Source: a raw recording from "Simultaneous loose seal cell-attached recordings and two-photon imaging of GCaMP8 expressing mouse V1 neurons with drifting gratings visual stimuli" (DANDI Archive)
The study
The authors compare green calcium sensors (jGCaMP8s/m/f, jGCaMP7f, XCaMP-Gf), delivered by AAV to layer 2/3 neurons, asking how quickly and sensitively fluorescence reports action potentials.

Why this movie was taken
It is one of many recordings pairing imaging with a loose-seal pipette on one neuron; it was not chosen for what it shows. Lightly anaesthetised male mouse 478404, jGCaMP7f (brighter when calcium rises), logged depth 107 µm. The recorded pyramidal neuron is about 42% from left, 61% from top of each panel. Top: fluorescence, fixed contrast. Bottom: dF/F against each pixel's 25th percentile in the clip, black -8.9%, white +71.0%, extra smoothing, dim pixels damped. Imaged at 122 Hz, 30 raw frames averaged per frame (about 0.25 s), so fast kinetics are blurred; 0.42 µm pixels; clip 0 to 59.53 s. Authors' motion correction; no bleaching correction stated. Full-field gratings (0.05 cycles/degree, 1 Hz) to the contralateral eye, 2 s each, start at 1.7 s and every 4 s: 0, 45, 90, 270, 315, 90, 315, 270, 90, 225, 90, 135, 45, 180, 135°; the last is cut by the clip end. Pipette log: one thresholded spike, 50.9 s (approximate).

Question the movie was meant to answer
Does fluorescence in the recorded neuron, other cells or neuropil change with its spiking or the gratings, and if so where and when?

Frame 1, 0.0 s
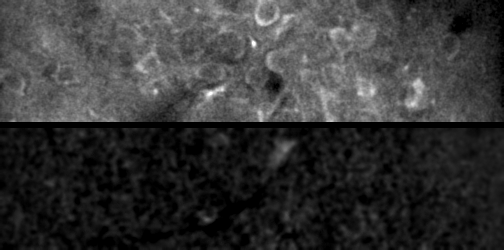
Layer 2/3 of mouse V1 is a dense sheet of pyramidal neurons and interneurons embedded in neuropil, the mesh of dendrites, axons and synapses between them. When a neuron fires, voltage-gated channels admit calcium, which binds jGCaMP7f and raises its fluorescence; pumps and buffers then return calcium to rest. Many V1 neurons prefer particular orientations or directions, so the gratings should drive different subsets, though light anaesthesia and sparse firing may leave many cells silent. The loose-seal pipette tests whether the recorded cell's fluorescence follows its own spikes.

The first grating is still 1.7 s away, and most of the tissue is near its low-calcium baseline, with almost no dF/F signal. Many somata, including the recorded pyramidal neuron, appear as rings because the sensor is largely excluded from the nucleus, as in healthy expressing cells. Cells that look bright in raw fluorescence may simply hold more sensor, since most show no matching dF/F. A wedge-shaped process or cell edge beside the brightest ring is modestly above its baseline, so it probably carries spontaneous calcium. A fainter rise lies along the bright structure just below the recorded neuron, whose soma looks quiet. The adjacent diagonal dark band could be a vessel or the pipette's path, and its negative dF/F may reflect small movement rather than falling calcium.

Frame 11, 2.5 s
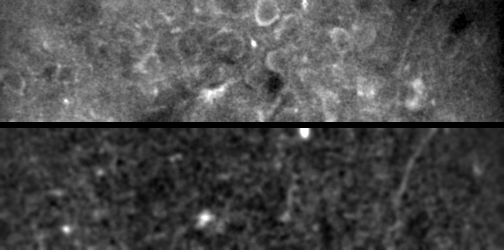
Within about a second of the 0° grating starting at 1.7 s, the neuropil gains a widespread dF/F rise that begins by 2.0 s and peaks at 2.5 s. Visually driven calcium entry into many small dendrites and axons could produce this, but one onset cannot establish a response.

Brighter local signals come from single processes. A beaded process on the left flares at 2.0 s and is gone by 2.5 s, when a spot at the upper edge, another at lower left and a long thin neurite at right stand out. These are probably calcium transients: the tissue hardly shifts in plane, and jGCaMP7f can lose half its signal within about 80 ms in thin boutons after a single spike (PMC12045362), so a flash lasting one or two samples is expected.

The recorded soma shows no clear calcium rise, consistent with its silent pipette log. The structure just below it brightens strongly and changes outline, so that signal may partly be a local change beside the pipette. Before the grating, the early wedge signal faded and a small cell with an upward process briefly brightened, probably spontaneously.

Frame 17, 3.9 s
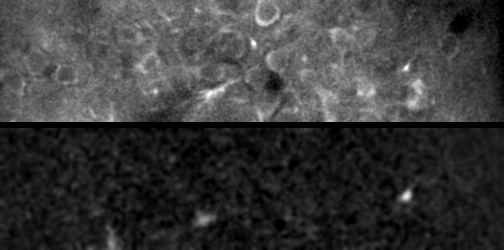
In the last 0.3 s of the 0° grating, two thin processes switch on together, probably as action potentials or local dendritic spikes let calcium in. A teardrop-shaped profile at right rises at 3.4 s, peaks at 3.7 s with a faint neurite trailing from it, and is fading by 3.9 s. A process at the lower-left border, already strong at 3.4 s, fades alongside it. Their small size suggests dendrites crossing the plane, and one coincidence cannot show that the grating drove them.

The upper-edge spot flashes again at 3.2 s, as does a curved neurite right of the recorded cell, while nearby somata keep their shape. Repeated rise and decay at fixed places supports calcium transients in these two, and their pairing hints at one neuron or shared input.

The neuropil signal dips by 3.0 s, partly recovers by 3.4 s, then falls as the stimulus ends, which may reflect the 1 Hz drift. The recorded soma stays quiet. The patch below it dims only slowly, which suits a local change there better than a spike-driven transient.

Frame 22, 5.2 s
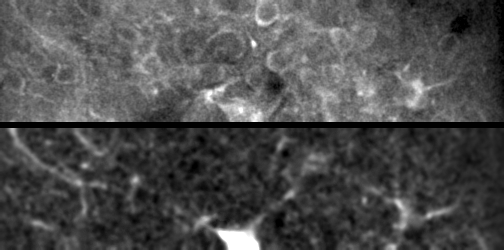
Between gratings, with none on screen from 3.7 to 5.7 s, several processes and at least one large cell body or thick dendrite load with calcium, so this activity is probably spontaneous or a late after-response. At 4.4 s a branch point lights up with two diverging dendrite-like arms. The arms fade first and the node is still dimming at 4.9 s. Its stable shape and decay fit a calcium transient, and thin branches generally clear calcium faster.

At 5.2 s a large triangular profile at the lower edge, just below the recorded neuron, saturates dF/F within one frame, with a process rising from its corner. It is probably an active pyramidal soma. Long neurites far to the left and a branched cell at right brighten with it, suggesting a shared burst of network activity. Somatic rings keep the same contrast through the burst, so tissue movement is unlikely to have produced it. The recorded soma shows no clear rise, matching its silent log, so this strong signal is not evidence of its firing.

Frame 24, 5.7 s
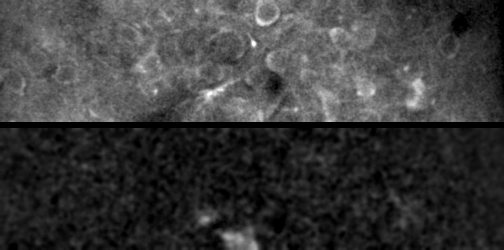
Calcium from the network burst is being cleared, and thin processes return to baseline before the large cell. The long neurites at far left and the arms of the branched cell at right lose most of their signal by 5.4 s and are nearly gone by 5.7 s, while the triangular profile below the recorded neuron falls from about 110% dF/F to about 30%. A thick soma or trunk holds more calcium per unit of membrane, and probably admitted more, so its pumps need longer. The surrounding neuropil dims too, as expected if shared input has ended.

One left-hand punctum, perhaps a bouton or spine, outlasts its neighbouring neurites, peaking at 5.4 s. The neurites' loss within 0.25 s is plausible clearance: in thin boutons jGCaMP7f can halve in about 0.1 s (PMC12045362). Somatic rings look crisper mainly because the neuropil around them has dimmed.

The recorded soma still shows no clear rise, matching its silent log. The 45° grating is only just starting, so this frame cannot yet test a response to it.

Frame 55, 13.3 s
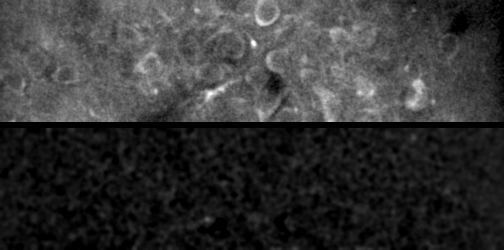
The network drops from scattered activity into near-silence, with two cells active first. The triangular profile below the recorded neuron decays to a weak signal by 6.1 s, then reloads during the 45° grating, saturating again at 6.6 s, and is gone by 8.1 s. A second rise this sharp means renewed spiking, not slow clearance of the first burst; the grating may or may not have caused it. Neuropil lifts only slightly at 6.4 s.

At 8.1 s, about 0.4 s after that grating ended, the branched cell at right loads calcium again through its body and diverging arms, and is back to baseline by 9.3 s. Its earlier transient also fell between gratings, so spontaneous firing seems likelier than tuning, though an off-response remains possible.

The 90° grating (9.7 to 11.7 s) brings no clear response in cell bodies, only a small neuropil lift at about 10.3 s and a fainter one near its end. The recorded soma stays quiet, as its pipette log predicts. The patch below it fades over seconds beside a region of negative dF/F, favouring a slow local change over spiking.

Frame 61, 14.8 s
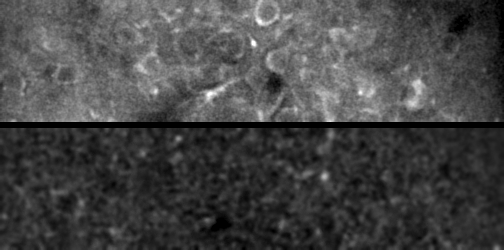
The 270° grating, on from 13.7 s, ends the silence with a weak, tissue-wide neuropil response. dF/F is still flat at 13.8 s, lifts at 14.0 s, sags by 14.5 s and is rising again at 14.8 s. A second rise within about a second, sampled every 0.25 s, roughly fits the 1 Hz drift, so synaptic drive probably lets calcium into many small dendrites and axons once per cycle. With the similar rise during the 0° grating, this strengthens the case for a visual response.

A structure at the upper edge right of the recorded neuron follows the same rhythm, lit at 14.0 and 14.8 s but not at 14.5 s, and a compact punctum beside a short neurite joins it at 14.8 s. These are probably dendrites or axons sharing the drive. A short process at upper left flares only at 13.8 s, too close to onset to attribute.

No soma clearly loads calcium. The recorded one stays quiet, as its log predicts, so this input seems largely subthreshold for visible cells.

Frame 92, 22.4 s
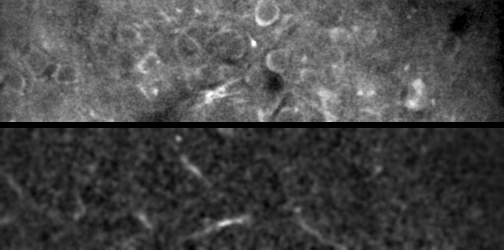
The neuropil follows two gratings in turn. The second cycle of the 270° response climbs to about 15.3 s, roughly 1.1 s after the first, as a bright punctum above the recorded neuron flares, and calcium is back to baseline by 16.2 s. Near-periodic peaks fit the 1 Hz drift. For the 315° grating, neuropil calcium rises by 18.0 s, peaks at 18.7 s, about 10 percentage points of dF/F up, with two hot patches beside the brightest ring, probably active dendrites or axons. It is nearly gone by 19.2 s, half a second before the stimulus ends, with a weak rebound near 19.9 s. Adapting or inhibited synaptic input could end it early.

From 21.1 s two oblique neurites brighten together and flicker to 22.4 s. Their shared ups and downs suggest calcium in related processes. They start before the 90° grating at 21.7 s, so it did not trigger them; neuropil has so far risen only slightly.

The streak below the recorded neuron is different: a second point along it brightens from about 15.3 s and stays lit through the blank, which suits a slow local change better than firing. The recorded soma shows no clear transient, matching its log.

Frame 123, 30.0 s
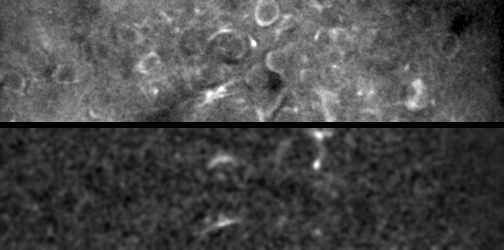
The neuropil responds again to 315°, and a separate burst follows in the blank. The 90° grating first gives a slow lift that peaks at 24.1 s, 0.4 s after offset, while the two oblique neurites brighten once more at about 23.1 s and fade. During the second 315° grating (25.7 to 27.7 s), neuropil calcium climbs to a peak at 26.8 to 27.1 s, about 10 percentage points up, as large as the first 315° response though slower. This repeat supports visual drive. A process right of the recorded neuron saturates at 26.6 s and decays over about 0.7 s, and one at the lower right border joins it.

At 28.5 to 28.8 s, about 1 s after offset, a branching dendrite-like process at the upper edge, ending in a bulb-like swelling, saturates while neurites across the field light up. It is almost clear by 29.3 s, then fires again at 29.8 to 30.0 s. Timing of the first burst in the blank favours spontaneous shared drive, though a late response is possible.

The rim of the large cell above the recorded neuron saturates at 29.8 s and is dimming at 30.0 s, perhaps from a crossing dendrite. It appears just as the 270° grating begins, too soon to attribute. The recorded soma stays quiet, matching its log.

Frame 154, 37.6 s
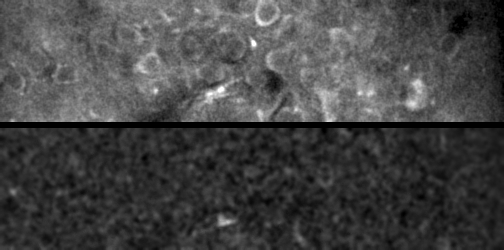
The neuropil again alternates with the stimulus. During the repeated 270° grating calcium rises at 30.2 s, sags at 30.7 s and returns from 31.0 to 31.5 s, with a few neurites lit at far left, and reaches baseline by 32.5 s, as expected when synaptic drive stops. Two rises about 1 s apart, as in the first 270° presentation, support a visual response. During 90° it rises at 33.7 s, dips near 34.7 s, then peaks at 35.7 s as the grating ends, and decays through the blank. The previous 90° grating also peaked around offset.

A broad profile at the lower right edge is already bright at 33.7 s, just as the 90° grating begins, and a straight dendrite-like process near it follows at 33.9 s; so early a start favours spontaneous firing. At 36.9 s, in the blank, the triangular profile below the recorded neuron briefly fires again.

The rim above the recorded neuron fades by 30.5 s and flashes again at 33.0 s, favouring transients in an overlying neurite over slow drift. In the streak below the recorded cell, the second point, about 5 µm from the first, becomes the brighter; both stay where they were, so one spot has not simply moved. The recorded soma stays quiet, matching its log.

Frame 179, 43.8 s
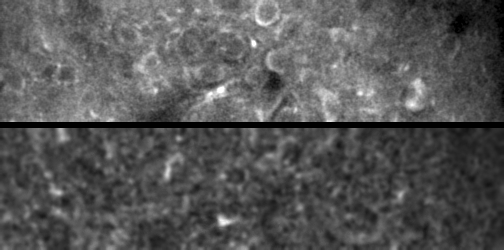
Calcium now builds in single neurites during one grating, and across the tissue at the end of the next. During the 225° grating (37.7 to 39.7 s), an arched, branching structure at right loads calcium by 38.6 s, peaks at 39.3 s and still holds some at 39.6 s, when a long oblique neurite beyond it is stronger; a left-hand punctum also saturates from 39.3 s. The structure's branches do not match those of the cell active at 5.2 and 8.1 s in the same neighbourhood, so it is probably another neuron's dendrite. Its signal lasts a second and climbs twice, so repeated firing or dendritic calcium entry probably sustained it. Overlap with one grating allows a visual response.

At 40.3 s, 0.6 s into the blank, a different profile at the lower right edge saturates within one frame with fine branches around it, and clears by 40.8 s, probably a spontaneous spike or burst.

The 90° grating draws a small early lift at 42.0 s. At 43.8 s, just 0.1 s after it ends, neuropil and several left-hand neurites rise together. Earlier 90° gratings also peaked around offset, at 24.1 and 35.7 s, so a late or off-response is plausible, although a spontaneous burst could coincide.

The recorded soma remains quiet, matching its log.

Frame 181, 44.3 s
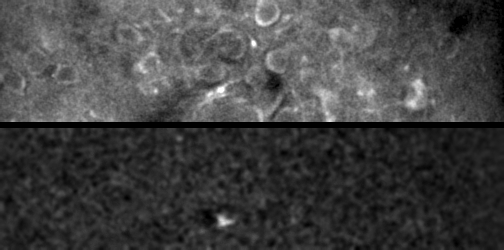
The brief burst ends almost as soon as it appeared, and the tissue is back at its low-calcium baseline 0.6 s into the blank. By 44.0 s roughly half of the neuropil signal has gone and the left-hand neurites have nearly faded; by 44.3 s both are close to flat. Synaptic drive has probably stopped, letting pumps clear calcium from these thin, high-surface processes. This fits either a late response to the 90° grating or a short spontaneous burst, so it does not settle the source.

A compact punctum to the lower right of the recorded neuron saturates dF/F only at 44.0 s, with a weaker spot near the upper edge. They may be spines, boutons or small dendrites. Loss within 0.25 s is compatible with jGCaMP7f, whose signal can halve in about 80 ms in boutons after one spike (PMC12045362), and somatic rings keep the same contrast from 44.0 to 44.3 s, so there is no sign that movement produced these flashes.

The recorded soma remains quiet, matching its log. The patch below it outlasts the burst unchanged, beside a darkened region, as a slow local change would.

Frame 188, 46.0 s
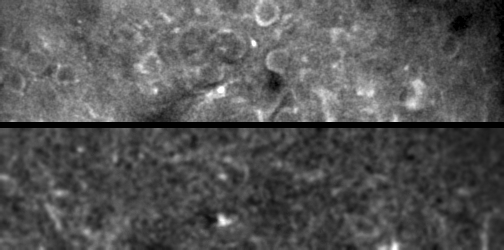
The 135° grating, on since 45.7 s, appears to end a quiet blank with a rapid rise in neuropil calcium. dF/F stays flat through 45.5 s, lifts slightly at 45.8 s, then rises by about 10 percentage points across much of the tissue at 46.0 s. Mouse V1 neurons usually respond within about 0.1 s, so synaptic drive opening calcium channels in many small dendrites and axons fits this timing, although a spontaneous burst could coincide with one onset.

An oblique neurite and several puncta at left brighten together, as do an upright process at far right and a compact profile at the lower edge that nearly saturates dF/F. These are probably active dendrites or axons. The large cell above the recorded neuron gains signal along its rim and at an inner spot; somatic rings elsewhere keep their contrast, so processes crossing that cell are likelier than a focal shift.

The recorded soma shows no clear rise beyond its neuropil, matching its silent log. The patch below it stays lit throughout the quiet, pointing to a slow local change there, not spiking.

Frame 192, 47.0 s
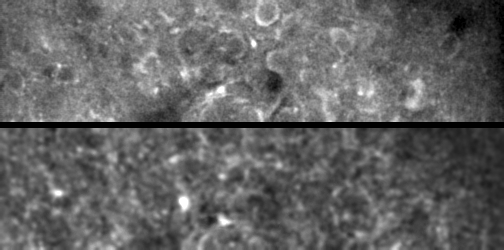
Neuropil calcium climbs through the first 1.3 s of the 135° grating and reaches its highest level so far at 47.0 s, about 18 percentage points above the blank. The neurites that flared at onset become lost in this rising background by about 46.5 s. A left-hand punctum brightens by 46.2 s and keeps rising, so its bouton, spine or small dendrite is probably being driven repeatedly. A sustained tissue-wide rise suits visual input better than a brief spontaneous burst, though no clear 1 Hz rhythm shows.

Just left of the recorded neuron, a compact profile builds slowly from 46.2 s, then saturates dF/F at 47.0 s, with a faint neurite above it. Strong calcium entry into a crossing dendrite is likely. Curved outlines appear at the lower edge in the same frame, but somatic rings keep their contrast and the tissue shows no in-plane shift, so these may also be active neurites.

The recorded soma rises no more than its surrounding neuropil, consistent with its silent log.

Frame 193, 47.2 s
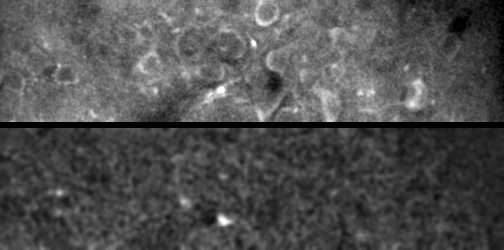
The neuropil signal falls by more than half at 47.2 s, with about 0.5 s of the 135° grating still to run, so the response does not last the full stimulus. Adapting or inhibited input, or a trough in the 1 Hz drive, could lower calcium entry, as could the end of a shared spontaneous burst. The compact profile left of the recorded neuron falls from saturated to weak, and the left-hand punctum dims too, as if both are clearing calcium.

The loss takes only 0.25 s, but other isolated transients here, such as that at 28.8 s, faded as steeply, and in thin boutons jGCaMP7f can halve in about 0.1 s (PMC12045362). Somatic rings look crisper at the same moment because the neuropil around them has dimmed; their own contrast is unchanged, and the tissue shows no in-plane shift. Calcium clearance after input stopped is therefore the simplest reading.

The recorded soma falls with its neuropil and shows no separate rise. The patch below it persists beside its darkened region.

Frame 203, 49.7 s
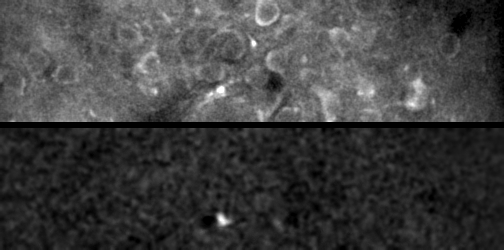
The tissue settles into a mostly quiet blank after the 135° grating ends at 47.7 s. Neuropil calcium has not rebounded by then, which weakens the 1 Hz trough idea from 47.2 s and favours adapting input or the end of a burst. The compact profile left of the recorded neuron and the left-hand punctum also reach baseline by 47.7 s, consistent with pumps clearing their remaining calcium.

One weak exception comes at about 48.4 s, when neuropil lifts by a few percent and two faint oblique neurites appear on the left, fading by 49.0 s. At 0.7 s after offset, this is probably a small spontaneous burst in a few axons or dendrites, though a late response to the grating remains possible.

The recorded soma shows no clear rise, matching its log; its single logged spike is still about 1.2 s away. The patch below it persists beside its darkened region, again favouring a slow local change. The 45° grating is only just starting, so no response can be judged.

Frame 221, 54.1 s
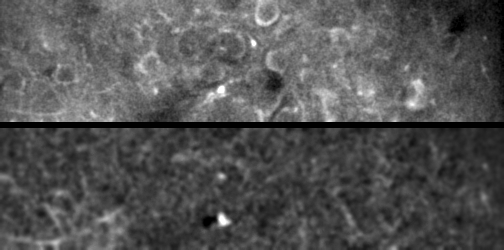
The recorded neuron shows its best candidate for a spike-linked signal. At 50.9 s, the time of its single logged spike, most of its somatic ring rises about 4 to 6 percentage points above the neuropil, stays up at 51.2 s and has faded by 51.4 s. This is among the largest such excursions of the ring so far, and few comparable areas rise as much at that moment. A small, brief rise suits one spike entering calcium, which averaging would blur. It remains tentative: one event, close to noise, with an oblique neurite crossing the cell's lower side at 51.2 s. A rise of similar size relative to nearby neuropil came at 18.7 s without a spike.

The tissue passes through two broad rises. Neuropil lifts only slightly during 45°, peaking at 51.4 s, and is flat by 52.6 s. It rises more strongly at 54.1 s, 0.4 s into the 180° grating, with a mesh of lower-left neurites, so visual drive is likely.

The arched structure active during 225° lights again at 51.4 to 52.1 s, spanning the end of 45° and the blank. A punctum right of the recorded neuron saturates at 52.4 s, as at 44.0 s, and profiles at right flare at 53.4 s, probably spontaneously. A spot inside the large cell above returns at 54.1 s, as at 46.0 s, so a crossing neurite is plausible there.

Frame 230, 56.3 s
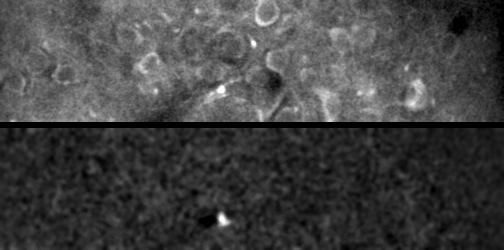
The 180° grating drives a clear two-peaked neuropil response that ends with the stimulus. Tissue-wide calcium, already up at 54.1 s, peaks at 54.3 s, sags at 54.9 s, peaks again at 55.1 s, remains raised at 55.6 s and nears baseline by 56.1 s, 0.4 s after offset. Peaks about 0.75 s apart, sampled every 0.25 s, fit the 1 Hz drift only loosely, so cyclic synaptic drive is plausible but not established by two cycles.

The spot inside the large cell above the recorded neuron weakens and recovers in step, supporting a crossing neurite. A process at upper left and neurites at the lower-left border join the second peak. The teardrop-shaped profile near the bright right-hand cell, last strongly active at 3.7 s, saturates at 54.3 s and decays over about a second.

At 55.6 s, a ring-shaped soma left of the large cell rises to about 23% dF/F, some 10 points above neuropil, and decays over the next 0.5 s, probably from spiking. It is one of the few convincing somatic transients here. The recorded soma follows its neuropil, matching its silent log.

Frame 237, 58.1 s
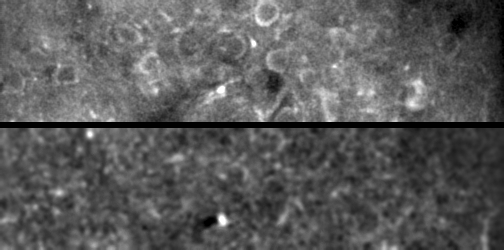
The second 135° grating, on from 57.7 s, is followed by a tissue-wide rise in neuropil calcium, repeating the response to the first. dF/F is flat through 57.6 s, lifts slightly at 57.8 s and is about 10 percentage points up by 58.1 s, nearly the same delay as before. An upright process at far right and a profile at the lower edge join in, probably the ones that lit at 46.0 s. This repeat makes visually driven synaptic input likelier than a coincident spontaneous burst. Somatic rings brighten no more than the neuropil around them and the tissue does not shift in plane, so a focal shift need not be invoked.

Puncta at left, one saturating at the upper edge, are probably active dendrites or boutons. An oblique process right of the recorded neuron is already lit at 57.3 s, before the grating, and peaks at 57.8 s, so its activity probably began spontaneously.

The recorded soma shows no rise beyond its neuropil, matching its silent log, and the patch below it persists.

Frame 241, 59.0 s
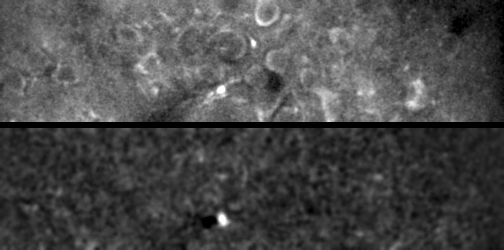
The neuropil response to the 135° grating again ends before the stimulus does, as it did the first time. Calcium stays raised through 58.3 s, weakens by 58.5 and 58.8 s and is nearly at baseline by 59.0 s, 1.3 s after onset; the first response collapsed at 1.5 s. That repeat favours adapting or inhibited synaptic input over a chance burst, although a trough in the 1 Hz drive remains possible.

Thin structures clear first: the upright far-right process and lower-edge profile fade into the neuropil by about 58.5 s. A punctum at the corner of an angular cell at left peaks near 58.3 s and decays over about 0.7 s, and the spot inside the large cell also fades gradually. Both time courses suit jGCaMP7f transients in small dendrites or boutons. The upper-edge punctum loses its signal within 0.25 s, which is still compatible with a brief transient in a bouton, where jGCaMP7f can halve in about 80 ms (PMC12045362).

The recorded soma stays quiet relative to its neuropil, matching its log, while the patch below it persists.

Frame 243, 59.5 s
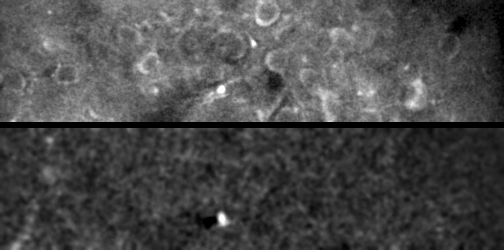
Neuropil calcium stays near baseline to the end of the clip, 1.8 s into the 135° grating. It also failed to rebound late in the first 135° presentation, so a 1 Hz trough is now unlikely, and adapting or inhibited input explains the early end better.

A few left-hand structures become active instead. A small punctum near the upper edge, barely raised at 59.3 s, strengthens by 59.5 s, when a soft-edged profile below it and an oblique neurite at the lower-left border join in. These are probably dendrites or axons admitting calcium, perhaps spontaneously. The rise is weak, and the clip ends before any decay could confirm a transient.

The recorded soma stays quiet, matching its log. The patch below it remains paired with its darkened region; the two bright points have exchanged rank without moving, as a slow local change beside the pipette would produce. Across the clip, neuropil followed most gratings, while the recorded soma gave only one small, tentative rise at the time of its single logged spike.

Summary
Layer 2/3 neurons and their neuropil admit calcium when synaptic input or spiking opens calcium channels, and jGCaMP7f brightens until pumps and buffers restore rest. Here most somata stayed near baseline, while neuropil and fine processes supplied most of the activity. Between gratings, a branch point lit up at 4.4 s, a large profile below the recorded neuron saturated at 5.2 s, and other bursts came at 28.8 and 40.3 s. These were probably spontaneous, though late responses remain possible.

Tissue-wide rises came during both 270° gratings (14.0 to 15.3 s; 30.2 to 31.5 s), both 315° gratings (peaks 18.7 and 27.0 s), both 135° gratings (from 46.0 and 58.1 s) and the 180° grating (54.1 to 55.6 s). After a weak first presentation, the later 90° gratings peaked around offset (24.1, 35.7 and 43.8 s). The recorded soma mostly followed its neuropil. Residual in-plane movement was negligible, and somatic rings kept their contrast during the main rises and falls checked, so these are unlikely to be focus changes.

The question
For neuropil, yes: averaged over gratings, dF/F was about 5 percentage points above its slowly rising baseline while gratings were on and about 1 point in the blanks. Responses to 135°, 180°, 270° and 315° were clear; those to 45° were weak. Other work also finds neuropil responding more reliably than nearby somata, especially under light anaesthesia (PMC5519560). Two peaks at 270° and at 180° loosely fit the 1 Hz drift. Too few repeats prevent any claim about tuning. Other cells' processes changed, but often between gratings.

For the recorded neuron, the link to spiking is suggestive. At 50.9 to 51.2 s, with the only logged spike, its somatic ring rose about 4 to 6 points above neuropil, one of its largest excursions, but near noise and with a neurite crossing it. Another recorded neuron in this mouse rose by roughly 30% after three spikes and 95% after five, so a small single-spike signal is believable. Single spikes are often missed even with good imaging (PMC8060029, for GCaMP6f).

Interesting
1. Neuropil responses to both 135° gratings and the first 315° grating ended early (47.2, about 59.0 and 19.2 s), whereas the 180° response lasted nearly to offset and 90° peaked late. Adaptation, inhibition or off-responses could shape the input differently. Confidence is moderate for the timing and low for the cause. Many randomised repeats would test it.

2. Branched processes loaded calcium with few convincing somatic transients (4.4, 28.8 and 38.6 s). This could reflect local dendritic spikes, or firing by neurons whose somata lie outside the plane. I am fairly confident of the transients, but not of their origin. Sparse labelling with volumetric imaging of soma and dendrites would separate these.

3. In the bright structure below the recorded neuron, a second point about 5.5 µm from the first brightened from about 15 s and became the brightest after about 32 s, while both points and the surrounding cells stayed in place. A slow local tilt or axial shift near the pipette, sensor redistribution or a lasting calcium load could do this. The change is clear, its cause uncertain. A static structural label and z-stacks before and after pipette withdrawal would help.

